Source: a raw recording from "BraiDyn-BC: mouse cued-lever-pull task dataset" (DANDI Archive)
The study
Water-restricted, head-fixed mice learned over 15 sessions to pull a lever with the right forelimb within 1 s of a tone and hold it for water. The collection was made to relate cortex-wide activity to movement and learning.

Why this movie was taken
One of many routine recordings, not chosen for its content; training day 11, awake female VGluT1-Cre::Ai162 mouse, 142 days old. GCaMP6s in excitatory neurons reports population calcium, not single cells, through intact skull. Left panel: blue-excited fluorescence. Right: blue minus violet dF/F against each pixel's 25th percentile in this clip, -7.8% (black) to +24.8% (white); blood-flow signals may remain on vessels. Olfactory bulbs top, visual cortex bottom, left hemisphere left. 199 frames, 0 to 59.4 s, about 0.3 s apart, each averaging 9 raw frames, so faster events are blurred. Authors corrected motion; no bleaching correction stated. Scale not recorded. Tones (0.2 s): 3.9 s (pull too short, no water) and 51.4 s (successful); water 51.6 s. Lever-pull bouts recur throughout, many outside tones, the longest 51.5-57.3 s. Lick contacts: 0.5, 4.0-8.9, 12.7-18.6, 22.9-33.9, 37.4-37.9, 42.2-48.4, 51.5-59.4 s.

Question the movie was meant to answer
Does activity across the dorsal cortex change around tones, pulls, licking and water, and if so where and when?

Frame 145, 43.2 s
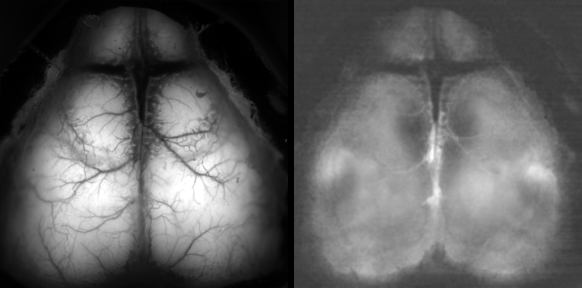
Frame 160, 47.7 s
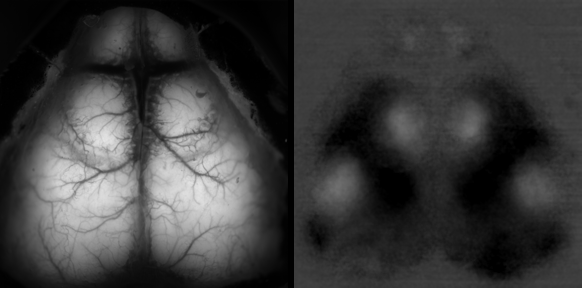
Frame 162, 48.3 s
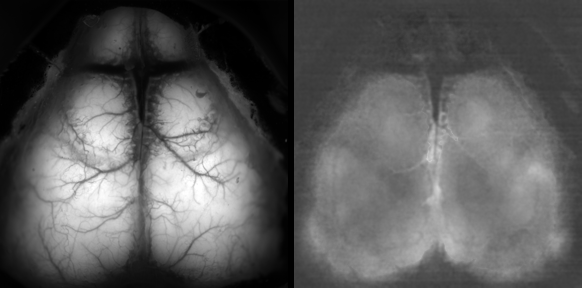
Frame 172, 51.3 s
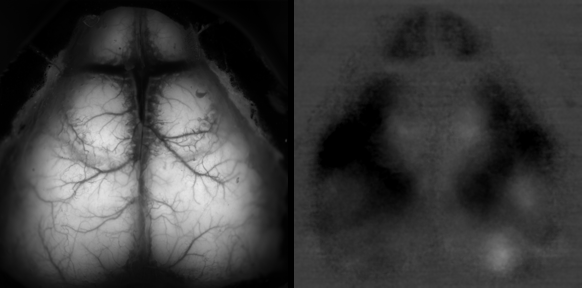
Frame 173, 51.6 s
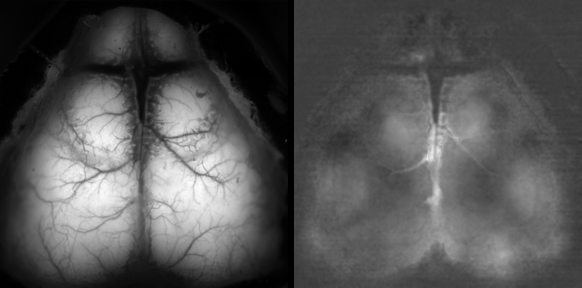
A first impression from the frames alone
A four-node bilateral circuit is active while anterolateral frontal, limb/trunk and right visual cortex are suppressed. Seen: at 47.1-47.7 s two medial frontal patches and two lateral patches (left stronger) sit above baseline while the cortex between and around them falls far below. No tone or pull falls here, and the sinus is not bright. At surge peaks (27.0, 43.2, 44.1 s) the same sites are relatively dark, so they behave as a unit opposed to the orofacial and limb network. Known: whisker sensory and whisker motor cortex are reciprocally connected, and whisker input in other mice can briefly suppress tongue and jaw cortex [PMC8285666]. Inference: a whisking or active-sensing state may compete with the pull/lick state. Lagging hyperaemia could deepen the surround but would not easily lift four discrete patches.

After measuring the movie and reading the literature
Whisker cortex network lights up between movement bouts
For about a second in one mouse, four patches that lie where whisker-sensing and whisker-moving cortex should be, in both hemispheres, became active together while the cortex around them was still falling after its last burst, a pairing already known from other mice.

Not tested: whisking was not recorded in these files, nothing was silenced, and no atlas or scale was available. Area names and any inhibition are therefore inference.

What is seen. After 47 s four patches rise together, two medial frontal and two lateral, left lateral stronger than right lateral. Their mean jumps 12 points in one frame while limb and anterolateral cortex keep falling, reaching the display floor by frame 160. The patches are present in raw blue signal and there is no image shift, so violet subtraction, blood flow and motion do not make them. Subtraction does deepen the limb low, and averaging nine frames hides order below 0.3 s. The clip was chosen without regard to content, but this event was picked as its most striking moment: it is 1 of 19 troughs here, with 1 of 11 on day 15 and 0 of 12 on day 6.

What it probably is. The positions fit barrel cortex and whisker motor cortex (published site about 1 mm in front of and lateral to bregma). With the event left out, a medial seed still singles out the lateral patches in 3 of 3 sessions of this mouse. In 0 of 3 other mice is the pattern that isolated, with rough alignment only.

Suppression or trough? Cortex surges and collapses every 2-4 s. The surround mean reaches -6 or lower in 8 other troughs of the clip, and its fall before this event resembles several others. Without regression the patches rise and fall with the surround. Medial cortex reaches half-rise before the surround in 40 of 41 corrected surges of this mouse, and in 38 of 42 in raw blue with a shorter lead; lateral cortex leads in only 18 of 44 raw-blue surges. In one other task mouse the medial lead is absent. The simplest account is an unusually early, isolated start of a surge whose pull came at 48.1 s. Against it, nodes are low in nearly all other troughs, so the selectivity here is not fully explained. Pull preparation, licking and whisking remain confounded: the node-surround difference peaks in the pull frame, but not significantly one frame earlier.

Known or new? The source text does not report it, though its pull-aligned maps (Fig. 7c) could not be seen. The four-node map is established by spike-triggered wide-field imaging (PMC5328594), and reduced orofacial activity after whisker input is published (PMC8285666). What is left is one clean example, and a medial lead in one mouse. Motion energy of the whisker pad at 30 Hz with unclipped signals, comparing whisking onsets with matched troughs, would decide it.

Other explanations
1. Active competition of a whisking state with the orofacial/limb network (first reader): about 20%. For: largest opposition in the clip, and PMC8285666 reports orofacial reduction after a whisker stimulus. Against: positive unregressed correlations, ordinary surround trajectory, and negative correlations partly forced by regression. The needed test (lows at whisking onset against matched troughs, 30 Hz, unclipped, with silencing) cannot be run here. 2. Haemodynamics or violet subtraction: under 5% for the nodes, which are in raw blue; estimated violet at nodes is -0.6 to 1.8 points in frames 158-160. It does deepen limb surround (+0.2 to +2.9 points, about half of the corrected drop at frame 159) and lengthens the apparent lead. 3. Motion, display or splice: under 2%. 4. Preparation of the 48.1 s pull, or licking, rather than whisking: about 20%, overlapping with the best explanation. For: the normalised node-surround difference peaks in the pull frame in main (0.37, circular-shift p 0.005) and day 6 (0.61, p 0.005) and with tones and licks on day 15 (p 0.01, 0.005). Against: not significant one frame before the pull (p 0.16 in both); lateral patches are not at forelimb sites.

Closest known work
Nearest: PMC5328594 (opened). Spikes of barrel-cortex neurons are linked, by wide-field GCaMP, to barrel and motor cortex of both hemispheres; example under anaesthesia, awake maps qualitatively similar. Same: the four-node map. Differs: spike-triggered averages of spontaneous activity, no lever task, no claim of a low limb/orofacial surround. PMC5196025 (opened): wS1 axons peak in wM1 at about 1.15 mm anterior, 0.87 mm lateral; layer 5 wM1 firing rises in the 100 ms before whisking. PMC8285666 (opened): whisker stimulus excites whisker areas and transiently lowers tongue-jaw cortex in expert mice; stimulus-evoked, and limb/trunk areas later increase. PMC9671502 (opened): cortical changes, including motor-cortex inhibition, seconds before self-initiated lever pulls; no four-node map in the passages read. PMC5798595 (not opened, abstract only): stimulation of many dorsal areas moves whiskers. Left as new: one clean example between pulls, and a medial lead in one mouse.

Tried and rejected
Noise and motion as cause: rejected. Violet subtraction making the nodes: rejected by raw blue. 'The sites behave as an opposed unit': rejected as a general statement (raw correlations positive). 'The patches usually start the surges': narrowed to the medial pair in this mouse. It fails in other2 (medial leads 5, lags 2 of 17; raw blue 4 and 3 of 18); it holds in other3 (9 of 11; 9 of 12) and is mixed in the resting mouse (10 lead, 3 lag of 14; raw blue 7 and 6 of 18), where lateral cortex lags (8 of 15). Lead before pulls: not significant one frame ahead (p 0.16). Generality across mice: medial-lateral r 0.41/0.56 and 0.52/0.17 in two task mice, but anterolateral cortex is coupled similarly (0.33/0.52, 0.32/0.52); -0.04/0.18 in the resting mouse. Other mice were aligned only by translation, so those negatives are weak.

